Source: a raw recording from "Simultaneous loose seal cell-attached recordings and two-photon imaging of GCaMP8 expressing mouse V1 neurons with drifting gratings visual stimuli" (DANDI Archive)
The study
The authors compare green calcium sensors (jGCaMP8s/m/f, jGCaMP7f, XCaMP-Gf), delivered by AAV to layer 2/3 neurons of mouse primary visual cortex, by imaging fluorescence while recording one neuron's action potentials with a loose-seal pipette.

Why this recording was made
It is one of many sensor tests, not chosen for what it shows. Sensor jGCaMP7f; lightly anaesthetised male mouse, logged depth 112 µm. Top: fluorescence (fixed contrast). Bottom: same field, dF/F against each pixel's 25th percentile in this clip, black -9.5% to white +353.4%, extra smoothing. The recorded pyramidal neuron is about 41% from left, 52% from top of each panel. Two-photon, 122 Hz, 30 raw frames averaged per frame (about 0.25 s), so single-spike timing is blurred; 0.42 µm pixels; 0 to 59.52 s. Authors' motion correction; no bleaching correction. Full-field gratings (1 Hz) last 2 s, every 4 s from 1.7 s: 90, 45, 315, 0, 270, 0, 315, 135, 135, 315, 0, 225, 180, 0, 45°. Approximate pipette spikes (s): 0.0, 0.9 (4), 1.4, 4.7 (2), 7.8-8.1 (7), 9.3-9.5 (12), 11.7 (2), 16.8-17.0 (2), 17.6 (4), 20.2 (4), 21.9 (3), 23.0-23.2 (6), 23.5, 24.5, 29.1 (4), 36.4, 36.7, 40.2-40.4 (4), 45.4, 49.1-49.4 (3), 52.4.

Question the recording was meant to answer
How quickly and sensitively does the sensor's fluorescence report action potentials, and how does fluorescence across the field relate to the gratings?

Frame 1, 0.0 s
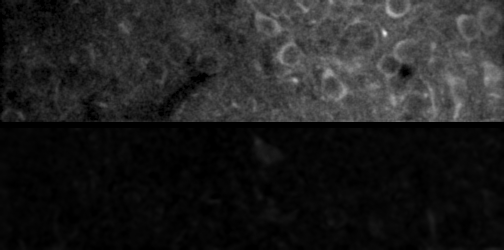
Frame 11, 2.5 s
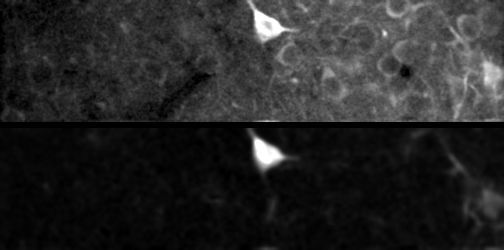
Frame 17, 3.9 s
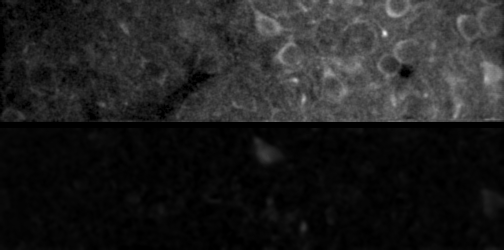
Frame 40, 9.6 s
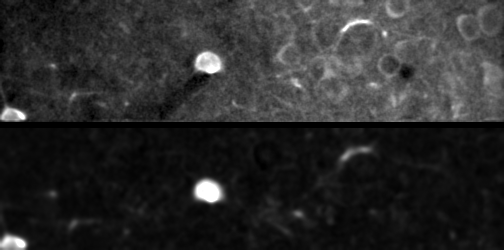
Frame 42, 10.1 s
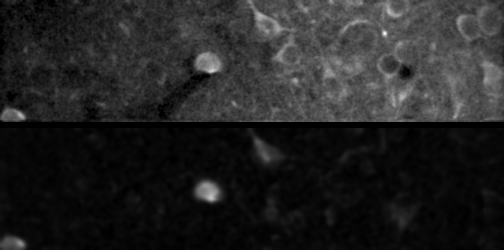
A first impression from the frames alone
Recorded neuron fires in almost every gap between gratings and in almost no grating. Seen: the soma stays dim during nearly all gratings, and its clear rises at about 8.1-8.4, 9.6, 20.4, 29.3, 40.6 and 49.4 s all begin between gratings. Counting intervals instead of spikes removes the weight of the large bursts. In the pipette list only 1 of 15 gratings (the second 0° trial) clearly contains spikes, against about 12 of 15 gaps, leaving aside the borderline pair at 11.7 s. Spikes are spread through the whole gap instead of clustering just after grating offset, which argues against a simple OFF response. Inference: full-field gratings may tonically suppress this cell (surround inhibition, or desynchronisation of an anaesthetised up/down rhythm). Alternative: a slow spontaneous rhythm happened to align with the 4 s cycle. It is one cell with unequal directions.

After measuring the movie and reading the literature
A visual neuron mostly silent during moving stripes
In one minute of recording from a lightly anaesthetised mouse, one visual cortex neuron fired in 13 of 15 grey-screen pauses but in only 1 of 15 moving-stripe presentations; whether the stripes silence it or the timing is chance is untested, and neurons suppressed by gratings are already known.

Most visual cortex neurons are described by what makes them fire. This one did nearly the reverse. In one minute, spikes fell in 1 of 15 gratings and in 13 of 15 grey gaps (12 without a pair on the boundary at 11.7 s). Counting bursts once, 2 of 20 events, or 3 with that pair, lie in gratings (interval shuffle, two-sided p=0.0003 or 0.0036), and the event rate is 0.067 per second in gratings against 0.606 in gaps. The stimulus cycle, 0.25 Hz, is the strongest frequency. The observation is real in this clip.

The decisive tests could not be run: the same cell's other trials and sweeps, exact spike times, long blanks, and varied contrast or size. The clip is 37% of the sweep, so a favourable minute may have been caught. Averaging cannot create pipette spikes, but it blurs optical onsets and hides single spikes.

Firing is flat across the gap (KS p=0.99), against a transient response to offset. The field is not quieter in gratings: 40 of 75 rises at 12 neighbouring ROIs fall in them. Two of the 12 do lean to gaps, one with 0 of 6 rises in gratings, so the cell is not wholly alone. Neuropil is higher in gratings by about 1.5%, not significantly (p=0.12), so a change of network rhythm is only weakly disfavoured. The cell's events coincide with small neuropil peaks beyond stimulus phase (0 of 14 shifts); it seems partly tied to network events (inference).

Against the reading: the optical trace alone does not reach significance (2 of 9 rises in gratings, p=0.18), the one responding 0° trial holds ten spikes, and four directions have a single trial. None of four other pyramidal recordings repeats it significantly; two fire mainly in gratings, and the same-subject one has three events. Among 159 recorded neurons a chance case this strong has probability 0.05 to 0.38.

Seen is the timing. Untested is the cause: surround inhibition, withdrawn excitation and sustained drive by grey all remain. I claim nothing beyond this one cell.

The source paper used gratings to raise activity and does not discuss such cells in the passages searched. The nearest opened paper, Millman et al. (PMC7591255), reports suppressed-by-contrast neurons, long known at 1-5%, with VIP cells a major source in V1. Dipoppa et al. (PMC5946730) model pyramidal cells as not suppressed by stimuli. What is left as new is one electrically recorded example labelled pyramidal. I give suppression by contrast about 55% and chance about 25%.

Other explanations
(1) Chance alignment of irregular spontaneous bursting, about 25%. FOR: posthoc choice; among 159 recorded neurons a chance case this strong has probability 0.05-0.38. Events coincide with small field-wide neuropil peaks (2.2% at +0.25 s, 97.5% null 1.9%; 0 of 14 phase-preserving shifts reach the observed 1.5%), so firing is partly network-linked. AGAINST: shuffle p 0.0003-0.0036; 0.25 Hz the top frequency.

(2) OFF or sustained grey-screen response, about 10%. FOR: firing lies in grey. AGAINST a transient OFF response: flat phase, KS p=0.99. Sustained grey drive is not excluded and looks the same here.

(3) Gratings desynchronise an up/down rhythm, about 7%. FOR: the neuropil link above. AGAINST: neuropil is not lower in gratings (+1.4 to +1.6%) and neighbours rise equally in both. But this movie's neuropil modulation is itself not significant (phase-randomised two-sided p=0.12), so this evidence is weak; no LFP.

(4) Labels shifted in this file, or missed spikes, about 3%. AGAINST: neuropil in 4 other movies peaks 0.25-0.5 s after onset; a 2 s shift would turn this movie's neuropil change to -1.6%; two other cells follow gratings. Here the neuropil is weak (best lag 3.75 s, rising before onset), so a file-specific shift is not strictly excluded.

(5) Averaging, projection or excerpting. The spikes come from the pipette, so 30-frame averaging, dF/F scaling, focus or vessel shadow cannot create them. Averaging blurs optical onsets by 0.25 s, matters for boundary bursts (9.5, 17.6 s), and makes optics insensitive to single spikes. Excerpting matters: the clip is raw frames 7345-14634 of 19520 (37%) and could have caught a favourable minute. Thresholded spike detection is approximate.

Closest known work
Nearest: PMC7591255 (opened), Millman et al. 2020. Full-field 1 Hz, 0.04 cycles/degree gratings in eight directions, mouse V1. States that 'suppressed-by-contrast' neurons (1-5%) have long been reported and that VIP cells are a major V1 source; L2/3 pyramidal cells as a population respond more at low than high contrast. Same: lowered activity to high-contrast full-field gratings. Different: GCaMP6f in Cre lines, running and stationary mice, blank and contrast series; here one loose-seal cell labelled pyramidal, lightly anaesthetised. Left as new: only one example with electrical spikes and a pyramidal label, cause untested.

PMC5946730 (opened by passages), Dipoppa et al. 2018: size responses by cell type; its model assumes Pyr and Pvalb cells 'are not suppressed by stimuli, as seen in the data', so a pyramidal example is less expected. Different: stimulus sizes and locomotion.

PMC7092962 (opened by passages): most superficial L2/3 cells are not driven by full-screen gratings; suggests surround suppression; vessel shadowing can give negative dF/F. Different: calcium dye, no spike record in the passages read.

PMC6098074 (opened by passages): surround suppression in CR+ and CR- cells, weaker under anaesthesia. Different question.

PMC12369306 (abstract in a check, not opened): optogenetic rebound in isoflurane-anaesthetised mouse V1. de Vries et al. 2020 known only as cited in PMC7591255.

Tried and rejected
Unlisted bursts in gratings: none above the 0.10 optical null, though single spikes are below it. Labels reversed: not in the other movies. Transient OFF: flat phase. Other rhythm: 0.25 Hz is the top peak. Field-wide quieting: not seen, but this movie's neuropil test is weak, p=0.12.

Results against a special cell: 2 of the 12 neighbouring ROIs also have 25% or fewer of their rises in gratings: (317,23), 0 of 6, one-sided p=0.016, and (186,34), 1 of 5; six of 12 are below half. The 0 of 6 ROI (410,57) in 71985 is similar. With 37 ROIs in six movies such cases are expected by chance. The cell at (10,115) has a single rise, at 9.3 s in a gap. ROIs include processes and edge spots, not only somata. The tenth literature search was spent before a dLGN search could run.

